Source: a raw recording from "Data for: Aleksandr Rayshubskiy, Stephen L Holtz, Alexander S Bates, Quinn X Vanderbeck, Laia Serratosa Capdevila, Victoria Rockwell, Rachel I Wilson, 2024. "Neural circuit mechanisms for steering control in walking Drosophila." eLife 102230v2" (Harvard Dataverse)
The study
The deposit holds 177 two-photon volumetric imaging trials of the central complex in living Drosophila, inferred to be tethered on a ball. Names suggest GCaMP6f in E-PG compass neurons, with pump puffs (presumably ATP) meant to activate P-EN1 neurons through the channel P2X2; controls lack the P-EN1 driver. All of this is inferred.

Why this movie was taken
It is one routine trial of the collection (control fly 02, trial 8), not chosen for its content. No puff is logged, so puff times are unknown. Top: green is channel 1 (inferred GCaMP6f), magenta the red detector (source unknown). Bottom: green dF/F of the same field, black-red-yellow-white for 0 to 2.3; F is each pixel's 20th percentile, with the divisor floored in dim areas. 250 frames, 0.2421 s each, cover 60.5 s. Each frame averages 3 volumes of 16 planes (nominal step 6 µm), so depths overlap. Images are spatially smoothed, contrast is fixed within the movie, and there is no motion correction, so brain movement can also change dF/F. The neuropil is not named (possibly the ellipsoid body seen obliquely) and may leave the field. Orientation and scale are unknown; walking is not shown.

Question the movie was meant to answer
Does the green signal change over the minute in this control fly, and if so where and when?

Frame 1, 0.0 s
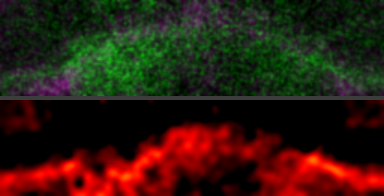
The arching neuropil in this field probably belongs to the central complex, where E-PG compass neurons, the inferred carriers of GCaMP6f, encode the fly's heading. In other work, each E-PG neuron has dendrites in one wedge of the ellipsoid body and sends its axon to the protocerebral bridge. Recurrent excitation and broad inhibition hold activity in a single bump, and P-EN neurons, which combine heading with turning signals, push that bump around the ring as the fly rotates. GCaMP6f brightens when spiking admits calcium, so a moving bright sector would report a changing heading estimate. ATP puffs should depolarise P-EN1 cells only where they express P2X2. This control lacks the P-EN1 driver, so the compass should follow its own inputs, and any puff-linked change would point to leak expression or a mechanical or sensory effect.

At the start, GCaMP is already above its low reference along much of the arch, with dF/F highest on both flanks and lower in the interior. Raw fluorescence favours one flank, but no single compact bump stands out. The compass neurons may be broadly active, or depth averaging may be merging wedges. Because the rise partly follows the neuropil's edge, a different brain position could also produce it.

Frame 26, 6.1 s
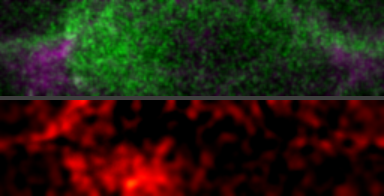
The compass neurons probably swept their activity bump about halfway round the neuropil, and the bump was still moving when the brain itself shifted. While the arch held still, raw GCaMP faded on the initially brighter flank, rose on the opposite flank by 1.9 s, was strongest at the crown at 3.4 to 3.6 s, lay between the crown and the first flank at 4.1 to 4.9 s, and was centred on that flank by 5.3 s. Neighbouring regions lit in order, as expected if E-PG neurons handed on a heading estimate while the fly turned, perhaps through native P-EN input, though walking is unseen.

Between 5.6 and 6.1 s the brain jumped by about 30% of the field's height. Much of the dF/F collapse is therefore displacement, and the broad edge-following rise at the start is mainly positional too. Some of the change looks real, because by 6.1 s the remaining signal lay low in the first flank, where a bump that continued its descent would be.

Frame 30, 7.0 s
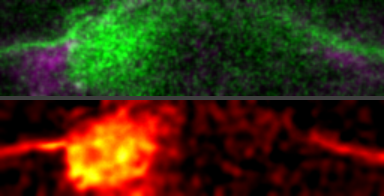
The compass neurons probably brought their bump from the lowest part of the first flank back up across the whole flank. From 6.1 to 6.6 s a small GCaMP focus persisted low in the flank while the tissue above stayed near its reference, so the earlier collapse included a real move downward as well as displacement. GCaMP then brightened across much of the flank by 6.8 s and strongly by 7.0 s, while the crown and opposite flank stayed low. A half-second, one-sided rise suits GCaMP6f reporting a burst of calcium entry, with recurrent excitation probably building the sector and broad inhibition keeping the rest quiet. An unlogged puff cannot be tested here.

The brain moved at the same time, by about 4% of the field's height between 6.6 and 6.8 s and about 5% more by 7.0 s. Displacement on that scale would change a region's dF/F by about 0.2 or less, whereas the flank rose by more than 1, so the rise is mainly calcium. The fibre bands beside the neuropil brightened with it. E-PG axons also run to the gall [PMC5440168], so these fibres may carry the same signal.

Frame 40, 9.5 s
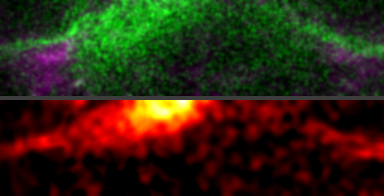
The compass neurons probably moved their activity back and forth between the lower part of the first flank and the crown, as E-PG cells would if the fly turned one way and then the other. GCaMP shifted low in the flank by 7.5 s, faded across it by 7.8 s, then returned by 8.3 s as an oblique sector reaching toward the crown. It dropped back into the flank at 8.7 s, weakened by 9.0 s, and concentrated beside the crown by 9.5 s while the lower flank went quiet.

Through 8.7 s the red-channel landmarks changed little, so displacement is unlikely to explain these reversals. The 7.8 s dip could be a weaker bump or one passing partly out of view. The brain settled back by about 4% of the field's height between 8.7 and 9.5 s, too little to account for a crown signal this strong. The opposite flank's neuropil stays low, consistent with broad inhibition. Such activity without the P-EN1 driver suggests native inputs, though a puff remains untestable.

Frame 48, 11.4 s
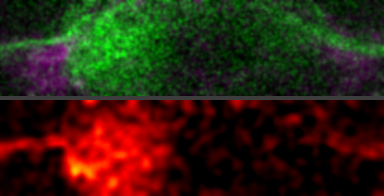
The compass neurons probably held their bump beside the crown for over a second, then carried it down the first flank. GCaMP stayed concentrated near the crown from 9.5 to 10.7 s, peaking around 10.4 s, while the lower flank stayed quiet. In other work, recurrent excitation holds such a bump while heading is steady.

By 10.9 s the crown had dropped and activity lay at a similar level along the whole flank. By 11.2 s it was centred in the lower part, where it remained at 11.4 s. Activity spread across the intervening wedges before reaching the lower flank, which fits a fast turn carrying the bump along the ring more than a jump. The brain barely moved during this exchange. The flank's lower dF/F need not mean weaker firing, because its raw GCaMP is bright and this often-active region probably has a higher reference. Nothing here identifies a puff.

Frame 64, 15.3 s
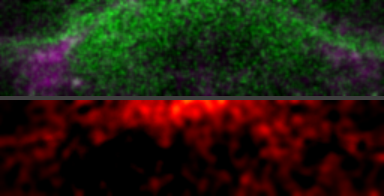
The compass neurons probably kept their bump mainly in the first flank for about three seconds, with a short excursion toward the crown, then carried it up the flank to the crown. GCaMP contracted toward the lower inner flank at 12.1 s and weakened by 12.6 s. It recovered as an oblique sector reaching toward the crown at 13.6 to 13.8 s, and dropped back low in the flank by 14.3 s. At 14.6 s only a weak lower remnant was left. Activity then climbed through the mid flank at 14.8 s and the upper flank at 15.1 s to the crown at 15.3 s, leaving the lower flank at or below its reference. Raw GCaMP dimmed there too, so this contrast is not just a dF/F artefact.

The red-channel landmarks stayed almost in place, arguing against displacement. Weak signal extends toward the opposite shoulder, and the crown sector may continue outside the field. The stepwise climb favours ordinary bump movement during a turn, with neighbouring wedges active in succession, but a puff response cannot be excluded.

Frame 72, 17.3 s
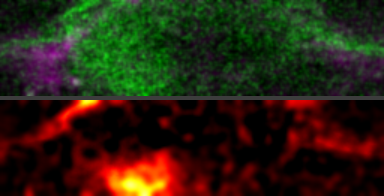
The compass neurons probably moved their bump from the crown to the lower inner part of the first flank, where it then strengthened for more than a second. The crown sector persisted at 15.6 s and was weaker at 15.8 s, and by 16.0 s GCaMP had faded there and a small sector had appeared low in the flank. The upper flank between them never lit clearly. The bump may have crossed it too quickly to resolve, gone round the dimmer opposite side, or jumped. In other work, E-PG bumps slide for small moves and jump for moves of about 90 degrees or more [PMC9286743]. The lower sector grew by 16.3 s and was broadest and brightest at 17.3 s, while the crown and opposite interior stayed low, as local excitation with broad inhibition would predict.

Raw GCaMP rose there too, and the brain moved by only about 1 to 3% of the field's height, so displacement adds little. The sector is cut off by the field's edge, so its full extent is unknown, and the slow build could also reflect more of it entering view.

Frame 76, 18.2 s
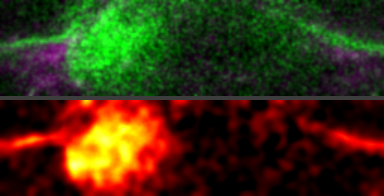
The compass neurons probably shifted their bump from the lower inner flank into the main body of the first flank, where it became much stronger. The lower sector held through 17.7 s. By 18.0 s its peak had fallen while GCaMP rose more weakly across the flank above and beside it, and by 18.2 s most of the flank was bright and the former lower focus had dimmed. This order fits E-PG cells handing activity to neighbouring wedges as the fly turns, with recurrent excitation then building the new sector. The opposite interior stayed low, as broad inhibition would predict.

The brain moved by only about 1% of the field's height between these frames and raw GCaMP also rose strongly, so neither displacement nor the dF/F reference explains the surge. The fibre bands beside the flank brightened with it, as neurites of the same cells could. An abrupt one-sided rise could also follow a puff-evoked sensory input, which remains untestable.

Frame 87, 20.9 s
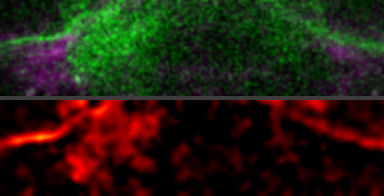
The compass neurons probably kept their bump in the first flank and swung it toward the crown and back, after which its activity waned. At 18.7 s GCaMP was still strong but lay as an oblique sector reaching toward the crown. This persistence supports real activity in the 18.2 s surge. By 19.2 s the signal had spread downward and weakened, and at 19.4 s it peaked in the lower inner flank at the field's edge, as a reversed turn would produce. That focus was gone by 19.9 s, leaving moderate, even activity that was only patchy by 20.9 s.

No other visible region brightened as the flank faded, unlike the earlier exchanges. The bump may have weakened, as E-PG activity can in other work when flies turn less [PMC5440168], or partly left the field. Raw GCaMP fell too, and the brain moved by no more than about 3% of the field's height, so displacement is not the cause.

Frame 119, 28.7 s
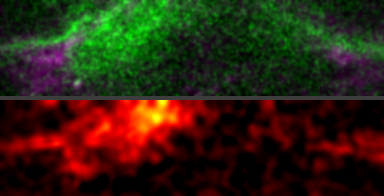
The compass neurons probably carried their bump round the lower part of the ring to the opposite flank, then back to the first flank. Activity stayed weak in the first flank at 22.1 s, filled it by 23.3 s, and gathered into a strong focus in its lower inner part at 23.6 to 24.1 s, so the earlier waning was reversible. At 24.3 s that focus weakened and spread along the field's lower edge toward the opposite side. By 24.5 to 24.8 s the opposite flank was moderately active and the first flank was below its reference. Raw GCaMP changed the same way, and broad inhibition may quiet the sector left behind. This order points to a route below the field's centre, with E-PG wedges active in succession during a turn.

The opposite side faded by 25.5 s and weak activity returned to the first flank by 25.8 s. The bump may have completed a lap over the crown or retraced its path. It strengthened as an oblique sector that peaked at 27.2 s, eased at 27.7 s and concentrated beside the crown by 28.7 s. The landmarks hardly moved. Without puff times, the surges cannot be tied to a stimulus.

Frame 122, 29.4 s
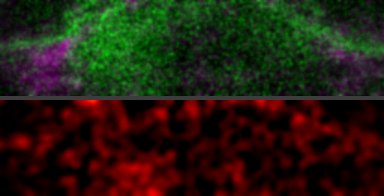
The compass neurons probably moved their bump away from the crown and down the first flank, losing strength on the way. The sector beside the crown persisted at 28.9 s, already slightly weaker. By 29.2 s GCaMP had dropped sharply there and spread as moderate activity through the flank, reaching lower tissue that had been near its reference. By 29.4 s the upper flank had faded too, leaving only a weak focus in the lower inner flank at the field's edge. This order repeats the descent at 18.7 to 19.4 s and fits E-PG cells handing activity to neighbouring wedges during a turn.

Raw GCaMP also dimmed in the upper flank, and the brain moved by no more than about 1% of the field's height, so the fall is mainly a loss of calcium signal. The opposite side rose only faintly and diffusely, with no new bump. The main sector may therefore have weakened, or continued below the field.

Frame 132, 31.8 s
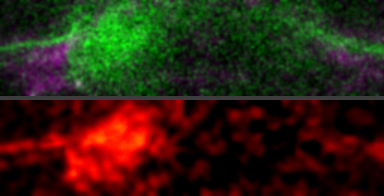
The compass neurons probably rebuilt their bump in the first flank within about two seconds, so the fade at 29.4 s was a brief lapse or excursion rather than lasting silence. GCaMP was weak and patchy across the flank at 29.9 s and slightly stronger low down at 30.1 s, then rose through most of the flank by 30.6 s. It eased at 31.1 s, recovered by 31.3 s with peaks in the mid flank and near its lower outer margin, and by 31.8 s was strongest in the upper flank. The opposite interior stayed low, as recurrent excitation with broad inhibition would predict. The final upward shift may be a small heading change, but the sector hardly travelled.

Raw GCaMP rose as well, and the small landmark stayed almost in place, favouring real calcium entry. The fibre band beside the flank brightened with it, as neurites of the same cells could. A puff-evoked sensory input remains untestable.

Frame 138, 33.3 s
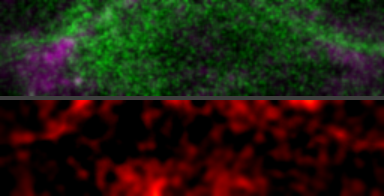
The compass neurons probably held their bump in the first flank briefly, then moved it down and inward, weakening as it went. GCaMP peaked in the upper and mid flank at 32.1 s and was still strong at 32.3 s, but by 32.6 s it had fallen to a patchy, moderate level. A focus then formed in the lower inner flank by 33.0 s. By 33.3 s most of the flank was near or below its reference, while weak activity ran along the field's lower edge from the inner flank toward the opposite interior. This repeats the first steps of the 23.6 to 24.8 s passage below the field and fits E-PG wedges handing on activity during a turn.

The landmarks moved by only about 1 to 2% of the field's height and raw GCaMP dimmed too, so displacement does not explain the loss. A small patch at the opposite shoulder's edge could be the bump beginning to appear there, but it is too weak to be sure.

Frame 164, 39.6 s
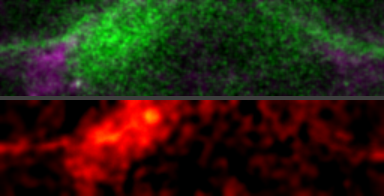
The compass neurons probably moved their bump to the opposite side more than once within six seconds, with returns to the first flank between and after. By 33.5 to 34.0 s GCaMP was moderate from the crown to the opposite shoulder while the first flank lay at or below its reference. After a weak low focus at 34.5 to 34.7 s, the opposite side was active again at 35.2 s, then only faint, diffuse signal remained. By 37.7 s moderate activity was back in the first flank. It then slipped low at 37.9 s and along the field's lower edge at 38.1 s, and the opposite flank was broadly active by 38.4 to 38.6 s with the first flank silent. At 39.4 s the first flank was weakly active, and by 39.6 s it held a strong oblique sector reaching toward the crown.

Raw GCaMP changed reciprocally and the landmarks barely moved, favouring E-PG activity relocating during turns, with broad inhibition silencing the sector left behind. The outward trip at 37.7 to 38.4 s again passed below the field's centre, while the return routes are unresolved. The repeated exchanges need no puff, but cannot exclude one.

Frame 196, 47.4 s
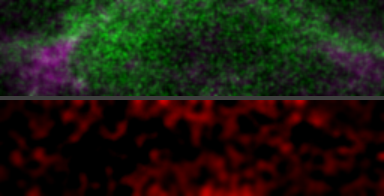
The compass neurons probably built their bump beside the crown three times, returning it to the first flank in between, and then let it fade. The oblique sector strengthened and slid to the crown by 40.1 to 40.3 s, then gave way to weak, even activity in the flank at 40.8 to 42.8 s. Within about a quarter-second a strong sector appeared between the crown and first flank (43.0 s). It stayed near the top of the dF/F range through 43.5 s, with the lower flank near or below reference. The flank was active again at 44.5 s and a third crown sector peaked at 45.9 s. By 46.7 s activity lay low in the flank, and at 47.4 s only faint diffuse signal remained. Recurrent excitation with broad inhibition could produce each sharp sector, and turns in alternating directions would carry it to and fro.

Raw GCaMP followed these changes while the landmarks moved by no more than about 2% of the field's height, favouring real calcium entry. In the final fade the bump may have weakened or left the field. A puff-evoked sensory surge remains possible.

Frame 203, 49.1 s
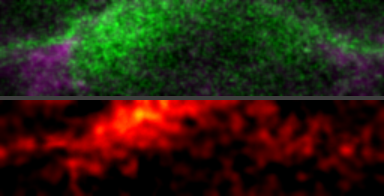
The compass neurons probably rebuilt their bump beside the crown over about a second and a half, so the loss at 47.4 s was a brief lapse or excursion. GCaMP was weak and patchy at 47.6 s, then formed a modest sector at the crown's field edge by 47.9 s as the diffuse signal along the lower inner edge faded. That sector held through 48.6 s, reaching somewhat lower, then strengthened by 48.8 s and extended obliquely down the upper flank by 49.1 s. Starting at the field edge, the bump may have re-entered from beyond the crown, or recurrent excitation may have rebuilt it in place. The lower inner flank and much of the opposite side stayed low, as broad inhibition would predict.

Raw GCaMP rose too, and the brain moved by no more than about 2% of the field's height, which is too little to produce a rise of this size. This gradual build does not itself point to a puff.

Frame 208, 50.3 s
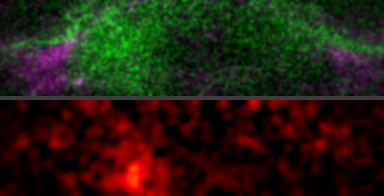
The compass neurons probably held their bump beside the crown for most of a second, then moved it to the lower inner part of the first flank. GCaMP peaked at the crown's field edge at 49.3 s and, after a small dip at 49.6 s, was still strong there at 49.8 s while the lower flank lay near or below its reference. The crown sector weakened by 50.1 s, and by 50.3 s it had faded as a compact focus formed low in the flank. The mid flank between them carried only weak signal, so the bump may have crossed it too quickly to resolve, or jumped, much as at 16.0 s.

Raw GCaMP dimmed near the crown and rose in the lower flank between 50.1 and 50.3 s. The small landmark barely moved in that step, favouring a real exchange, probably during a fast turn. The opposite flank showed no comparable surge, and a puff remains untestable.

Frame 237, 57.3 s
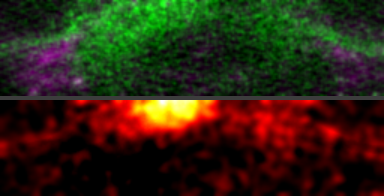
The compass neurons probably shuttled their bump within the first flank, let it lapse for about two seconds, then swung it from the crown down the flank and back. Activity spread through the flank at 50.8 s, dropped low at 51.3 s, and rose to the mid flank by 52.2 s before fading. From about 53.2 to 55.2 s no region was clearly active, so the bump had weakened or left view. It reappeared beside the crown, faintly at 55.4 s and strongly at 55.6 to 55.9 s. At 56.1 s most of the flank was active, at 56.4 s a near-maximal focus lay low in it, and by 56.9 s activity was back at the crown. It was near-maximal there at 57.3 s, with weaker activity at the opposite shoulder.

This fast swing fits a turn and its reversal, with recurrent excitation and broad inhibition sharpening each sector. The descent crossed the flank in order, while the return was too quick to follow. Raw GCaMP changed with it and the brain moved by about 2% of the field's height at most, making real calcium entry likely. An unlogged puff remains possible.

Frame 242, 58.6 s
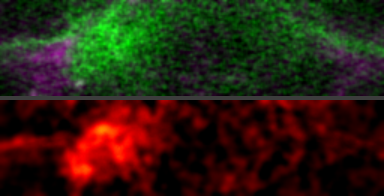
The compass neurons probably carried their bump from the crown onto the opposite shoulder and then returned it to the first flank, all within about a second. GCaMP was still strong at the crown at 57.6 s, fell to a moderate level spread toward the opposite shoulder by 57.8 s, and was centred on that shoulder by 58.1 s with the first flank below its reference. At 58.3 s both sides were weakly active, and by 58.6 s the first flank was strong and the shoulder had faded. So the bump can also reach the opposite side over the crown, whereas the clearest earlier trips there, at 24 and 38 s, passed below. The return could be a jump or an unseen path.

Raw GCaMP changed reciprocally and the landmarks moved by about 1% of the field's height or less, favouring E-PG activity following a turn and its reversal. The bump's move from one set of wedges to the next explains the crown's quick drop. A puff remains untestable.

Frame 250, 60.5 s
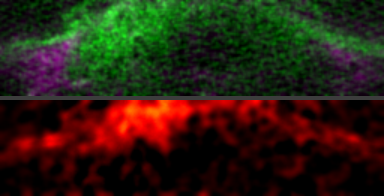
The compass neurons probably moved their bump from the first flank to beside the crown as the trial ended, after a brief drop in activity. At 58.8 s GCaMP still filled the flank, with a focus at its lower outer margin. At 59.0 to 59.3 s the signal was weak everywhere, and one frame later the flank was strong again. Raw GCaMP in the flank fell by about a quarter and recovered. The brain stayed within about 2% of the field's height and was little displaced between the weak and the recovered frames, so the lapse looks real, either a weaker bump or one briefly out of view. From 59.5 to 59.8 s activity became oblique and reached the crown. It persisted there at 60.3 and 60.5 s while the lower flank emptied, as local excitation and broad inhibition would predict during a turn.

Over the minute, GCaMP changed repeatedly, mainly between the first flank, including its lower part, and the crown, with brief visits to the opposite side. This fits native compass activity without P-EN1 activation, but no change can be tied to a puff.

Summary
The imaged cells are probably E-PG compass neurons, whose activity bump tracks heading in other work. Recurrent loops with P-EN neurons maintain and shift that bump during turns, and inhibition keeps it single [PMC5440168]. Here GCaMP seldom settled for more than a few seconds. In the first six seconds activity swept in order from the opposite flank (1.9 s) over the crown (3.4 s) into the first flank (5.3 s) and its lower part (6.1 s). It then moved mainly between the first flank and crown. It stayed beside the crown from 9.5 to 10.7 s, came down through the flank at 10.9 s, remained there mostly until 14.3 s, and climbed back to the crown by 15.3 s. It visited the opposite side around 24.8, 34.0, 35.2, 38.6 and 58.1 s. It weakened or left view near 20.9 to 22.1, 29.4, 47.4, 53.2 to 55.2 and 59.0 s, each time returning. Strong crown sectors appeared at 40.1, 43.0 to 43.5, 45.9, 55.9 and 57.3 s, and the trial ended with one there. One large brain shift, between 5.6 and 6.1 s, produced much of the dF/F collapse then and most of the edge-following rise before it. Later movement was small.

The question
Yes, GCaMP changed throughout the minute, chiefly in the first flank and crown and occasionally on the opposite side. The best evidence is reciprocal and ordered: the sweep in the first six seconds, the climb from lower flank to crown at 14.6 to 15.3 s, the passage from lower flank to opposite flank at 23.6 to 24.8 s, and the crown-to-lower-flank move at 50.1 to 50.3 s. Raw GCaMP changed the same way. After 9 s the brain stayed within about 4% of the field's height, which would change a region's dF/F by about 0.2 or less, while the strong sectors rose by 1 or more. The movie cannot show whether any change followed a puff, because puff times and walking are missing. Two other trials of this fly with no logged puff show the same irregular wandering. Two puffed control trials showed no consistent rise after the pulses, whereas one trial with P2X2 in P-EN1 neurons rose within about a second of each pulse. These few trials favour native activity here but do not prove it.

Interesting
1. The bump favoured the first flank and crown over the opposite side, which was the most active region in about a tenth of frames. The fly may have kept to a limited range of headings, as in menotaxis. Confidence is low, because the field is cropped, raw GCaMP is about twice as bright on the first flank, and other trials of this fly favour the same side. Whole-ring imaging with ball tracking and a rotated visual scene would separate heading preference from view bias.

2. Visible activity waned for about one to two seconds, then rebuilt, most clearly at 53.2 to 55.6 s. The bump may weaken when the fly turns less or stops, or leave the field. Confidence is high that the visible signal fell, but low on the cause. Motion-corrected whole-ring amplitude could be compared with walking speed.

3. Some exchanges skipped the mid flank (16.0 and 50.3 s), whereas others passed neighbouring regions in order, both below the centre (23.6 to 24.8 s and 37.7 to 38.4 s) and over the crown (57.6 to 58.1 s). The network may both jump and flow, as E-PG bumps do for large and small moves in other work [PMC9286743]. Confidence is low for true jumps, because fast flow could look like a jump. Faster imaging with measured turning, with and without P-EN silencing, would test this.

